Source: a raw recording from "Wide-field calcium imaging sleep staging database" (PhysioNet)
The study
A collection of GCaMP recordings from 12 mice at 16.81 Hz, in 10 s epochs that the authors scored as wake, NREM sleep, REM sleep or artefact. The collection is for sleep staging from wide-field calcium imaging.

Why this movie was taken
It is one minute of one recording among many, picked to include a change of scored state if there was one, not for what it shows; it may be uneventful. Live widefield GCaMP imaging (a calcium sensor) of the whole dorsal cortex; single cells are not resolved. One panel, front of the brain apparently up, black outside the brain. Mid-grey is baseline, white +3.4%, black -3.4%, with one contrast for the whole movie. The authors' processing appears to have removed the whole-brain mean, so activity shared by the whole cortex is hidden and regions can look opposed. 504 frames cover 0 to 60 s (about 0.12 s each), each the mean of 2, enlarged 4-fold. Scale not recorded. No stimulus is mentioned. Authors' scores: NREM 0-20 s, awake 20-30 s, NREM 30-60 s. Genotype and the cells carrying GCaMP are not stated.

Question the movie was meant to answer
How does the spatial pattern of cortical calcium signal vary over this minute, and does it differ between epochs scored as NREM sleep and as awake?

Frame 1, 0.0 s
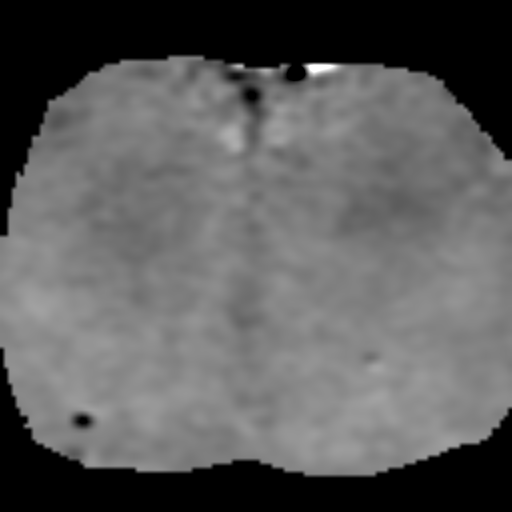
The dorsal cortex of both hemispheres is in view, meeting at the midline, with frontal and motor areas toward the front, somatosensory cortex at the sides, and retrosplenial and visual cortex behind. GCaMP brightens when calcium enters active cells, so each point probably reports pooled spiking and synaptic input, blurred by the sensor's kinetics and possibly by blood absorption. In other work, NREM cortical neurons alternate between depolarised up states and silent down states, producing slow waves that often spread across areas, while noradrenaline and acetylcholine rise at waking and break up this rhythm. The recording probes whether regional patterns change when a scored awake epoch interrupts NREM.

Now, in an epoch scored NREM, the cortex shows only weak regional differences. Lateral fronto-parietal territory, probably motor and somatosensory, sits slightly below baseline in both hemispheres, while posterior cortex is slightly above it. This rough symmetry fits callosal and shared thalamic coupling. Because the whole-brain mean appears to have been removed, a shared up or down state would be hidden, and the front-back contrast need not mean true opposition. The strongest extremes, at the frontal midline and a small posterior spot, are probably vessel or surface artefacts. One frame cannot confirm sleep.

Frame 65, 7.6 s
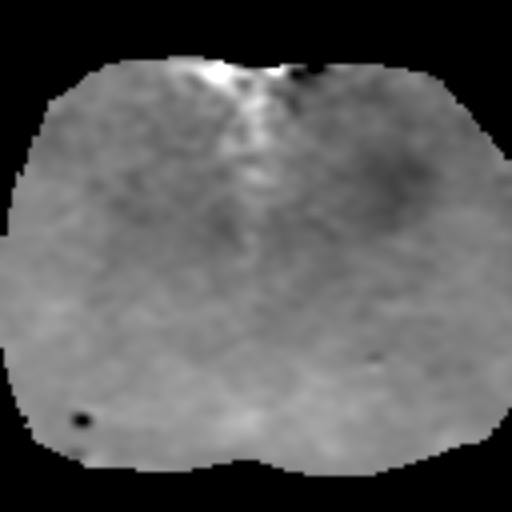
Still within scored NREM, frontal, motor and somatosensory populations repeatedly rise and fall against the rest of cortex, with anterolateral and central cortex out of step. The anterolateral rim rises at 1.3 s while central cortex is low on both sides; central cortex recovers by about 2.1 s as the rim falls to its own low at 2.5 s. The pattern then repeats more slowly, with central cortex low again from 2.6 s and the rim raised from 3.3 to 4.5 s. At 6.3 s frontoparietal cortex dips on both sides, and by 7.6 s the deepest dip lies in anterolateral cortex of the hemisphere opposite the fixed dark posterior spot, with posterior cortex relatively brighter.

Staggered lulls in firing would give this pattern, with callosal links keeping the sides only loosely matched. The phases last about a second or more, whereas slow-wave silent states elsewhere mostly last hundreds of milliseconds (PMC5401891) and only some exceed a second (PMC9942432). A lull here therefore more likely groups several slow waves, smoothed by GCaMP, than one down state. Mean removal could create the posterior rise. The frontal midline flips sign erratically and now forms a bright streak, probably sinus blood or movement.

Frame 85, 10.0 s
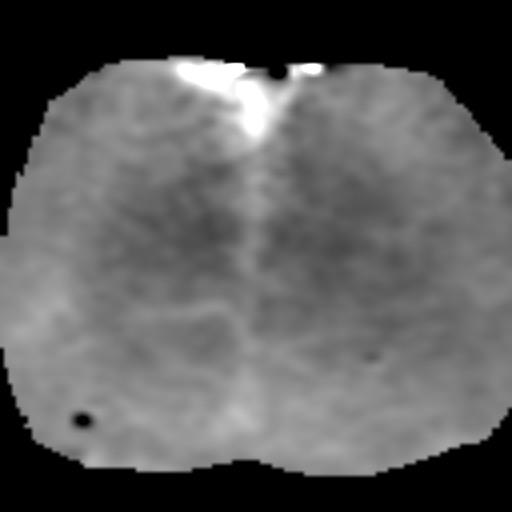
The relative lull deepens to more than 1% and moves backward and toward the midline, as expected if neighbouring cortical populations quieten in turn. Anterolateral cortex opposite the dark spot is lowest at about 8.6 s, when the dip already spans frontal cortex on both sides and parietal cortex behind it is raised. Contrast weakens briefly at 9.0-9.2 s, then medial motor and somatosensory cortex is lowest on both sides at 9.5-9.7 s. Parietal cortex opposite the spot follows at 9.9 s, while anterolateral cortex recovers. Delta waves in anaesthetised mice also run front to back but cross the cortex in about 0.16 s (PMC5648115). A delay near 1.3 s therefore suggests a slow shift in excitability, or successive local lulls, rather than one slow wave sweeping past.

Blood probably contributes too: the midline streak strengthens mainly after 8.5 s, behind the cortical dip, and a thin vessel-like branch brightens in parietal cortex by 10.0 s. If quieter cortex draws less blood, its vessels absorb less light and look brighter, and the same change would distort the tissue signal.

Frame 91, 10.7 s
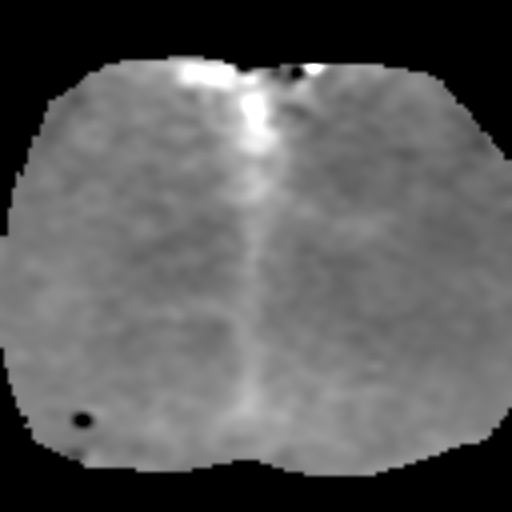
Medial motor and somatosensory populations leave their lull, probably by regaining firing, while the quiet territory lingers further back and to the side. On both sides the central dip shrinks from about 1% at 10.0 s to 0.2-0.4% by 10.7 s, as the posterior excess also shrinks. In the hemisphere of the dark spot it mostly fades in place. In the other, lateral parietal cortex is lowest at 10.1-10.3 s and still about 0.5% low at 10.7 s, when central cortex has nearly recovered. This continues the backward order of the dip, although no sharp front crosses the cortex. With the mean removed, a fall elsewhere could also level the contrast.

The midline is still brightening along its length about a second after the central trough, and a thin oblique branch into frontal cortex opposite the spot is clearest at 10.3-10.5 s. That delay fits blood volume falling after neurons quieten; elsewhere haemoglobin trails GCaMP by about 0.65 s (PMC5648115). The frontal end changes shape between frames, faster than blood volume usually does, so pulsation or slight movement probably adds to it.

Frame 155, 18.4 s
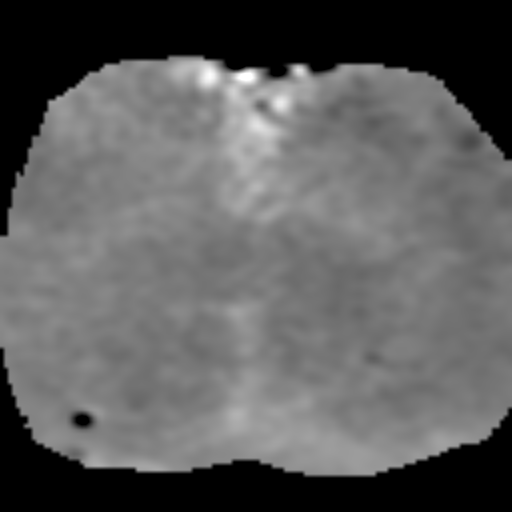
Cortical populations pass through a quieter, flatter stretch, then go through a second lull in the same order as the first. From 12.0 to 14.6 s regional contrast is weak, with only shallow lows in anterolateral and lateral cortex opposite the dark spot. The anterolateral low deepens to about 0.9% at 16.0 s. Central cortex then dips on both sides at 16.7-16.9 s, parietal cortex at 17.1 s and lateral parietal cortex at about 17.6 s, by only 0.3-0.5%, and by 18.4 s the contrast has largely faded. The repeat suggests a preferred front-to-back route for slow changes in excitability, at a pace again too slow for a single delta wave. No awake-scored time has been reached yet.

The midline stays bright along its length through the flat stretch, and it and its side branches sharpen again near 17.3 s and weaken by 18.4 s. Brightness that outlasts the first dip by seconds favours a blood-volume change over vessels merely lacking the tissue's calcium fall. Pial arteries in sleeping mice show large slow oscillations in NREM (PMC9941497), although movement could contribute.

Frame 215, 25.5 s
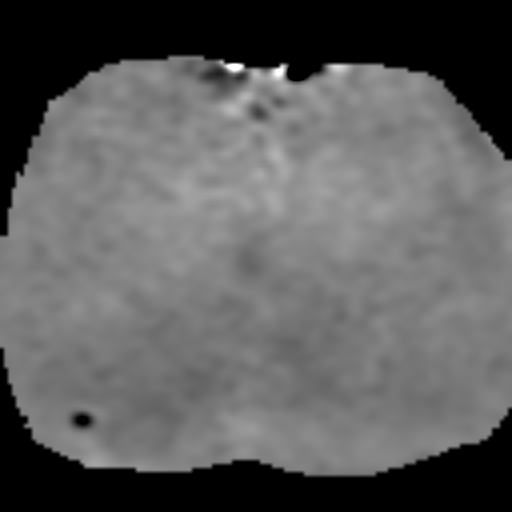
Cortical regions cross into the awake-scored epoch without an abrupt change at 20 s, and the cycle of frontal excess and lull simply carries on. Medial motor cortex rises by about 0.6% on both sides at 19.2 s, still in scored NREM. Anterolateral cortex opposite the dark spot then falls to 0.8% below the mean at 20.4 s while parietal cortex is briefly raised. A weaker low of 0.3-0.4% reaches central cortex at 21.0-21.4 s and parietal cortex near 22.0 s. This is the order of the 16.0-17.6 s lull at almost the same frontal depth, so the sequence is not confined to scored NREM. Regions are nearly even at 23.2-24.0 s, then central and medial motor cortex rises by 0.5-0.6% on both sides from 24.8 s, over low posteromedial cortex.

In other work, arousal desynchronises cortical neurons and movement raises sensorimotor activity, which could explain this last shift. However, NREM produced a similar frontal excess at 19.2 s, and mean removal would hide a global rise on waking. Drowsiness within the awake epoch would also fit.

The frontal midline is brightest at 21.6 s, about a second after the anterolateral low, and recedes by 25.5 s, as blood following neuronal activity would.

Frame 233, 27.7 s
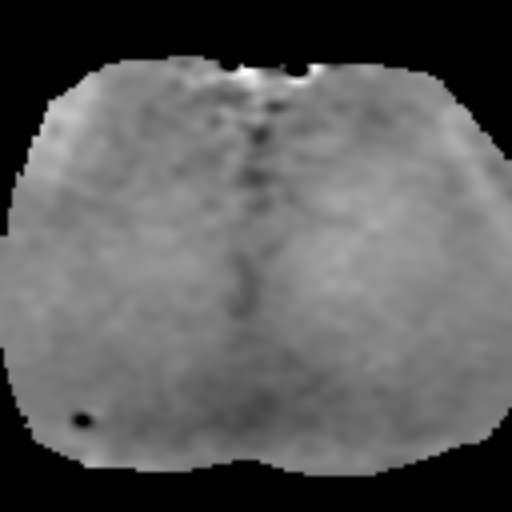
Sensorimotor cortex opposite the dark spot probably becomes briefly more active, and a movement of the brain or head then swamps the picture. The bilateral frontal excess of 25.5 s fades until regions are nearly even at 26.8-27.3 s. At 27.4 s central cortex opposite the spot rises by about 0.4% within one or two frames and stays raised, which fits a local burst of neuronal firing. The matching rise in the other hemisphere, the dark midline and the much deeper posteromedial low appear only at 27.7 s, in a single 0.12 s step, together with straight-edged bright bands along both anterolateral borders.

So abrupt a change across midline, borders and distant areas at once fits displacement better than calcium, so most of the 27.7 s pattern should not be read as neuronal. Movement would suit this awake-scored epoch and could itself drive sensorimotor neurons, but no behaviour is recorded here.

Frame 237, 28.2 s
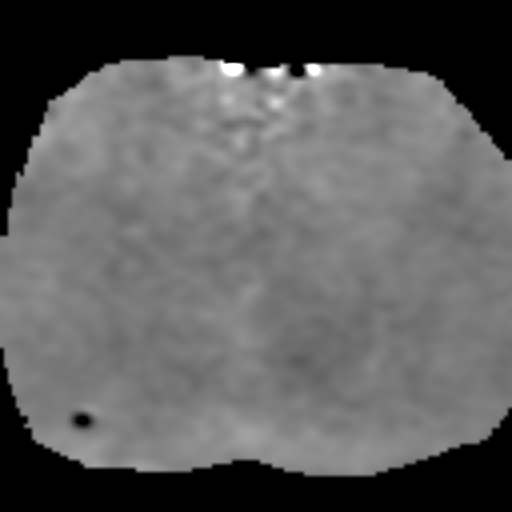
The cortex settles back to nearly even relative calcium by 28.2 s, after reversals too fast to be calcium. At 27.8 s the midline turns bright, parietal cortex falls on both sides and the posterior edge opposite the dark spot brightens. By 27.9 s the midline is dark again and posteromedial cortex low. GCaMP cannot rise and decay in successive 0.12 s steps, and a single burst of reversals touching midline, borders and distant areas fits brain movement better than heartbeat, which would recur.

Through these reversals sensorimotor cortex opposite the spot stays raised by about 0.3-0.5%, falling through 28.0 s and almost level by 28.2 s. As it was already raised at 27.4 s, before the disturbance, a local activation of roughly 0.6 s probably lies beneath. Movement would suit this awake-scored epoch, but these frames do not show body movement or arousal itself.

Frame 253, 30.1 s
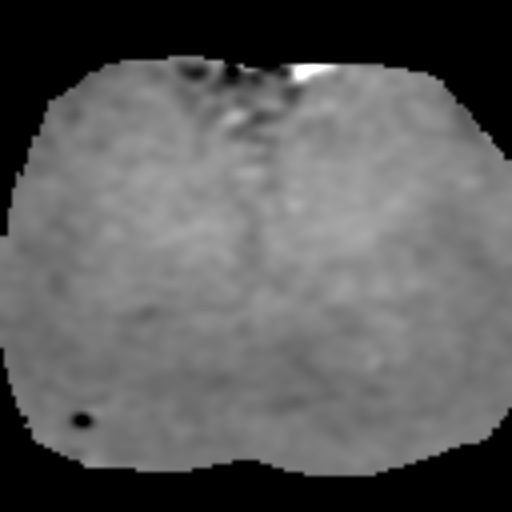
A patch of frontal cortex, probably motor, becomes more active than the rest, and the activity then appears to pass backward and toward the midline. Regional calcium is nearly even through 29.1 s. Anterolateral frontal cortex opposite the dark spot rises by 29.5 s, and by 29.7 s both sides are raised, by about 0.9% there and 0.7% on the other side, while parietal and posterior cortex is relatively low. By 30.1 s the excess lies in central sensorimotor cortex and the anterolateral rim has dropped.

This smooth, bilateral sequence over about 0.6 s fits rising excitability spreading through local and callosal connections better than pulsation, although successive local activations or movement-driven activity remain possible. The lateral-then-medial order matches the earlier dips. It begins before the scored return to NREM at 30 s, so sleep-like activity may have resumed within the awake-scored epoch. However, a lull ran the same course at 20.4-22.0 s in that epoch, so the order alone does not mark NREM.

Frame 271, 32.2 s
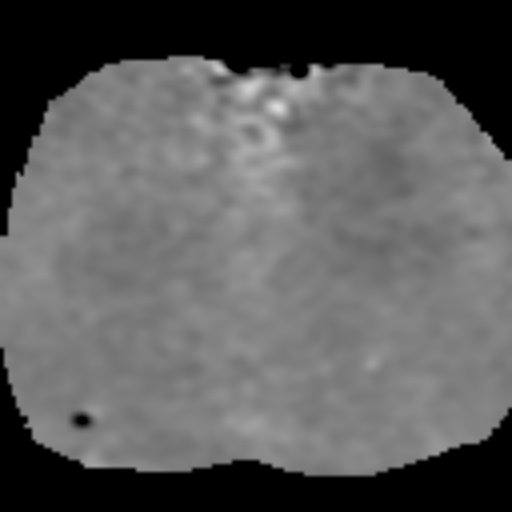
The sensorimotor excess moves further back and outward as it wanes over about 1.5 s, as expected if raised excitability passes through neighbouring areas, now in the epoch scored NREM. Central cortex is most raised at 30.2-30.5 s, mainly opposite the dark spot, and the excess reaches parietal cortex there by 30.5 s. Lateral parietal cortex of that hemisphere peaks near 31.2 s, about 1.5 s after the frontal rise at 29.7 s. Anterolateral cortex rises a second time at 30.4 s, so repeated local activations fit as well as one travelling wave. Contrast is nearly flat at 31.8 s. At 32.2 s anterolateral motor cortex looks low on that side, but it was level one frame before, too sudden a change to read as a down state.

The frontal midline is darkest at 30.6-31.1 s, after the cortical peak, and is still dark at 31.8 s over nearly even cortex. This lag fits extra blood drawn by the active cortex and absorbing light, though movement could add to it.

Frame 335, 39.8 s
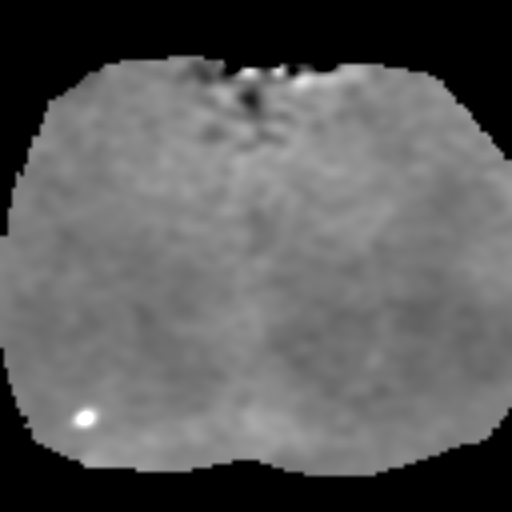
The low at 32.2 s is gone within about 0.2 s, so it was a flicker and not a lull, and cortex then stays nearly even through 36.0 s apart from brief anterolateral rises. A weak lull then follows the familiar order. Anterolateral cortex dips by about 0.3% on both sides near 36.9 s, central cortex at 37.8 s, parietal cortex at 38.4 s, by 0.5% opposite the posterior spot, and lateral parietal cortex by about 39.2 s. By 39.8 s frontal and motor cortex has swung to about 0.5% above the mean on both sides, with parietal and lateral posterior cortex still low. More than 2 s from front to side again suggests successive slow changes in excitability. The flat stretch within scored NREM shows that evenness alone does not mark waking.

The frontal midline brightens at 38.3-38.6 s as the dip deepens, as blood leaving quieter cortex would make it. The posterior spot flips from dark to strongly bright in one step at 38.6 s, with no matching change around it, so it probably marks surface debris or a window defect rather than neurons.

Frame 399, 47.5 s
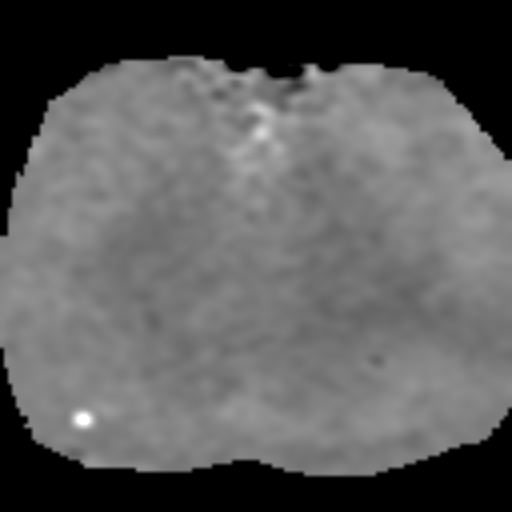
Frontal populations stay slightly more active than the rest for several seconds, and only weak lulls follow. The frontal excess of 39.8 s fades by 40.5 s, but medial motor cortex rises again by about 0.5% on both sides at 42.9-43.1 s, above faintly low parietal and posterior cortex. At 45.0 s parietal and lateral parietal cortex dips by 0.3-0.5%, barely involving motor cortex, and recovers by 46.2 s. By 47.5 s another weak low of 0.2-0.6% runs from central into lateral parietal cortex on both sides, more strongly opposite the posterior spot.

Neither dip starts at the front: the regions fall within about 0.3 s of one another, so the front-to-back order is not obligatory. Shared thalamic or callosal input could quieten these areas together, although residual blood signals may contribute. The midline changes little at 45.0 s, as expected after so small a dip. The spot stays bright throughout, favouring a lasting surface change over a neuronal event. Dark posterior edges at 40.0 and 43.0 s, each brief, suggest slight movement.

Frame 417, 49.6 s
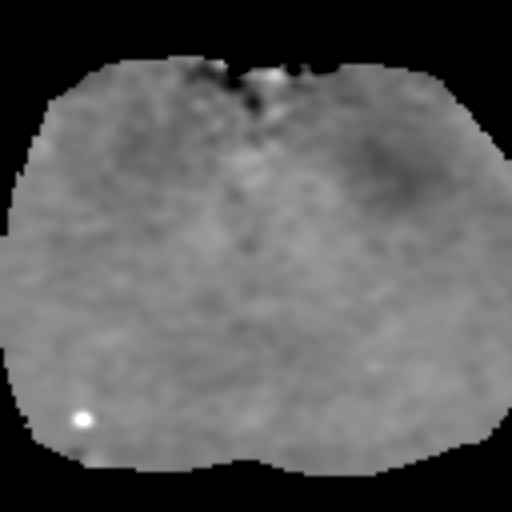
Cortical populations finish one local lull and probably start another at the front. From 47.5 to 48.5 s medial frontal and central cortex recovers while the remaining low sits in lateral parietal cortex on both sides, more clearly opposite the posterior spot. At 48.9 s a new low appears in anterolateral frontal cortex of that hemisphere, before the lateral parietal low has fully gone. It weakens at 49.3 s, then by 49.6 s is about 1% deep and has a fainter partner in the other hemisphere, as callosal or shared thalamic coupling would give. Central and parietal cortex behind it is rising meanwhile.

This frontal, anterolateral start resembles most of the earlier lulls, though not those at 45.0 and 47.5 s. The overlap of old and new lows suggests that regions quieten semi-independently. The dip's weakening at 49.3 s could mean a failed first attempt, or just fluctuation near noise. Mean removal still hides any shared slow wave.

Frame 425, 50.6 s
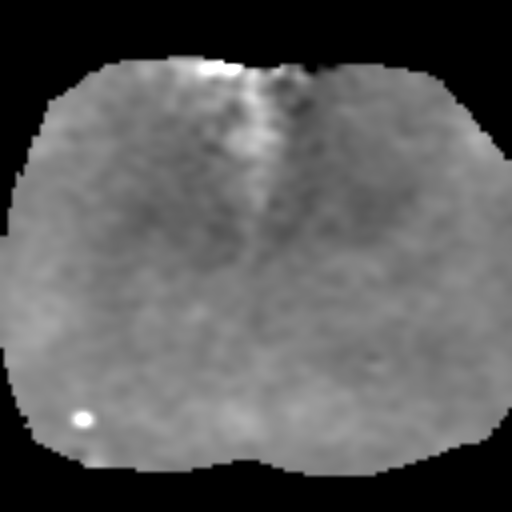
The frontal populations that went quiet at 49.6 s do not simply recover. The lull now probably recruits their neighbours, first medially and then backward. The low stays in anterolateral frontal cortex opposite the posterior spot through 50.0 s, broadens toward the midline by 50.1 s, and by 50.6 s lies in central motor and medial somatosensory cortex on both sides, while the anterolateral rims are relatively bright. This strengthens the lateral-then-medial sequence and makes gradual spread more plausible, though the contrast weakens at 50.2 s, so staggered local lulls remain possible.

Just before the low arrives, parietal cortex rises on both sides from about 49.4 s, peaking at 50.0 s and reaching over 1% opposite the spot. It may be firing more while frontal neurons are already quiet, but mean removal could exaggerate that opposition. The excess is nearly lost by 50.2 s, fast for GCaMP, so slight movement may sharpen its end.

The midline is dark at the parietal peak and turns bright frontally during the central low, which could reflect blood following activity, vessels lacking the tissue's calcium swing, or movement.

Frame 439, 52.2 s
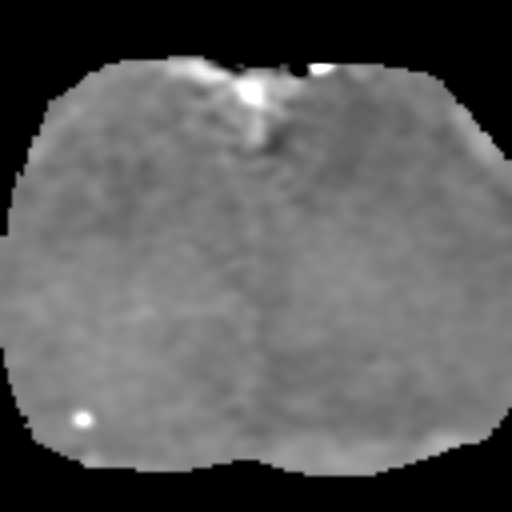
Medial motor and somatosensory populations reach the bottom of their lull, and in one hemisphere the quiet then moves further back. The low is deepest at about 51.1 s, near 1% on both sides, so the side opposite the posterior spot does not always dip most. Central cortex then recovers over about a second. In the hemisphere opposite the spot, parietal cortex is lowest at 51.5 s, by about 0.6%, and lateral parietal cortex at 51.9 s, roughly 2 s after the anterolateral low; at 52.0 s much of that hemisphere is still about 0.4-0.6% low. In the other hemisphere the dip fades mainly in place. This supports slow front-to-back recruitment, at least on one side.

The frontal midline is brightest at 51.5 s, about half a second after the central trough, as a fall in blood volume would give. At 52.2 s most of the midline loses its brightness and parietal cortex jumps by about 0.4% in one step, with thin bright bands at the borders. So quick a change points to slight movement rather than a neuronal event.

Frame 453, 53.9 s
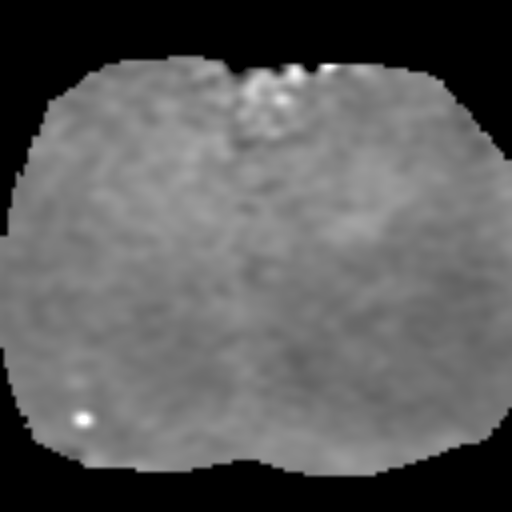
The hemisphere opposite the posterior spot is still in the tail of the large lull, which clears from the front and leaves posterior cortex relatively quiet. After the jump at 52.2 s, lows of roughly half a percent are again seen there in anterolateral, lateral and parietal cortex at 52.5-52.8 s, while central and medial cortex is already near the mean. By 53.1-53.3 s the low lies mainly in lateral and parietal cortex. By 53.9 s frontal and sensorimotor cortex is slightly raised on both sides, while parietal and posteromedial cortex is low, more so opposite the spot. This front-to-back shift suits staggered recovery followed by frontal activation, but mean removal could turn a frontal rise into an apparent posterior low. A small somatosensory patch opposite the spot brightens in place from 53.1 s, perhaps local activity or a vessel.

The midline brightens again along its length at 52.5 s, then fades as frontal cortex recovers. Its loss and rapid return support brief movement at 52.2 s over a slow blood change in between.

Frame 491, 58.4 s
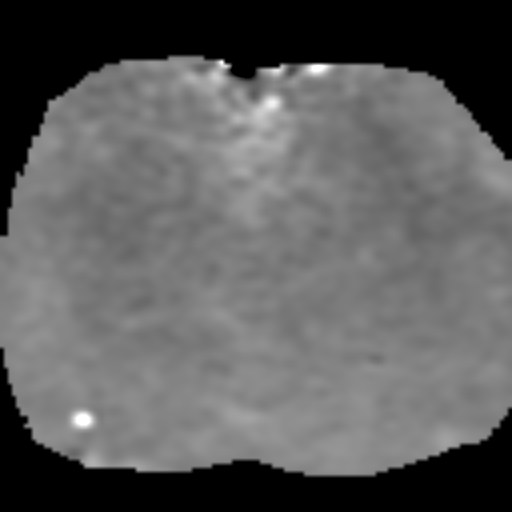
Medial motor and somatosensory populations stay relatively active for about two seconds, the anterolateral rim then quietens, and a strong medial frontal burst follows. Frontal cortex peaks at 54.2-54.5 s, by about 0.4-0.8% on both sides. The excess narrows beside the midline by 55.5 s and reaches parietal cortex weakly near 55.9 s opposite the posterior spot. From 55.9 to 57.2 s anterolateral frontal cortex on that side is about 0.5% low, with a weaker partner opposite, while medial cortex stays faintly raised. At 57.9-58.2 s medial frontal motor cortex rises sharply on both sides of the midline, by about 0.8% on the stronger side, with parietal cortex low behind it. It subsides by 58.4 s, leaving shallow lateral lows and relatively bright posterior cortex.

The anterolateral low is followed by medial activation rather than a medial dip, so the usual order fails here. Mean removal may exaggerate the parietal low.

The frontal midline is darkest at 55.2-55.5 s, about a second after the frontal peak, as blood following activity would be. It is bright during the 58.1 s burst, so it does not simply mirror the cortex.

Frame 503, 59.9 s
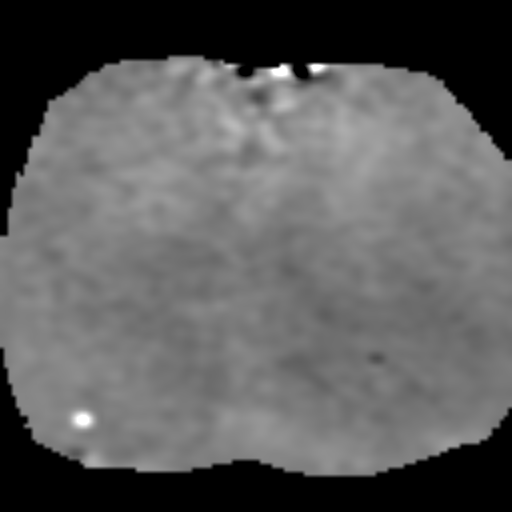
Medial motor populations opposite the posterior spot stay active after the 58.1 s burst and fire again. Medial frontal cortex there is still raised at 58.6 s while lateral cortex is low, and by 58.9 s a compact patch is clearly raised in frontal motor cortex, with only a faint partner in the other hemisphere. Its excess spreads thin over the anterolateral frontal cortex at 59.0-59.3 s, with a low behind it in parietal and lateral cortex, and is weak by 59.4 s. A bilateral frontal excess returns by 59.9 s, over low parietal and posterolateral cortex, again more so opposite the spot. Repeated local bursts of frontal firing would fit, although mean removal could exaggerate the posterior low.

No medial dip followed the anterolateral low at 57 s, so the lateral-then-medial sequence is a tendency, not a rule. Across the minute the two deep medial dips fall in scored NREM, but flat stretches, frontal excesses and a weaker front-to-back lull occur in both states, so one short awake epoch shows no clear spatial signature.

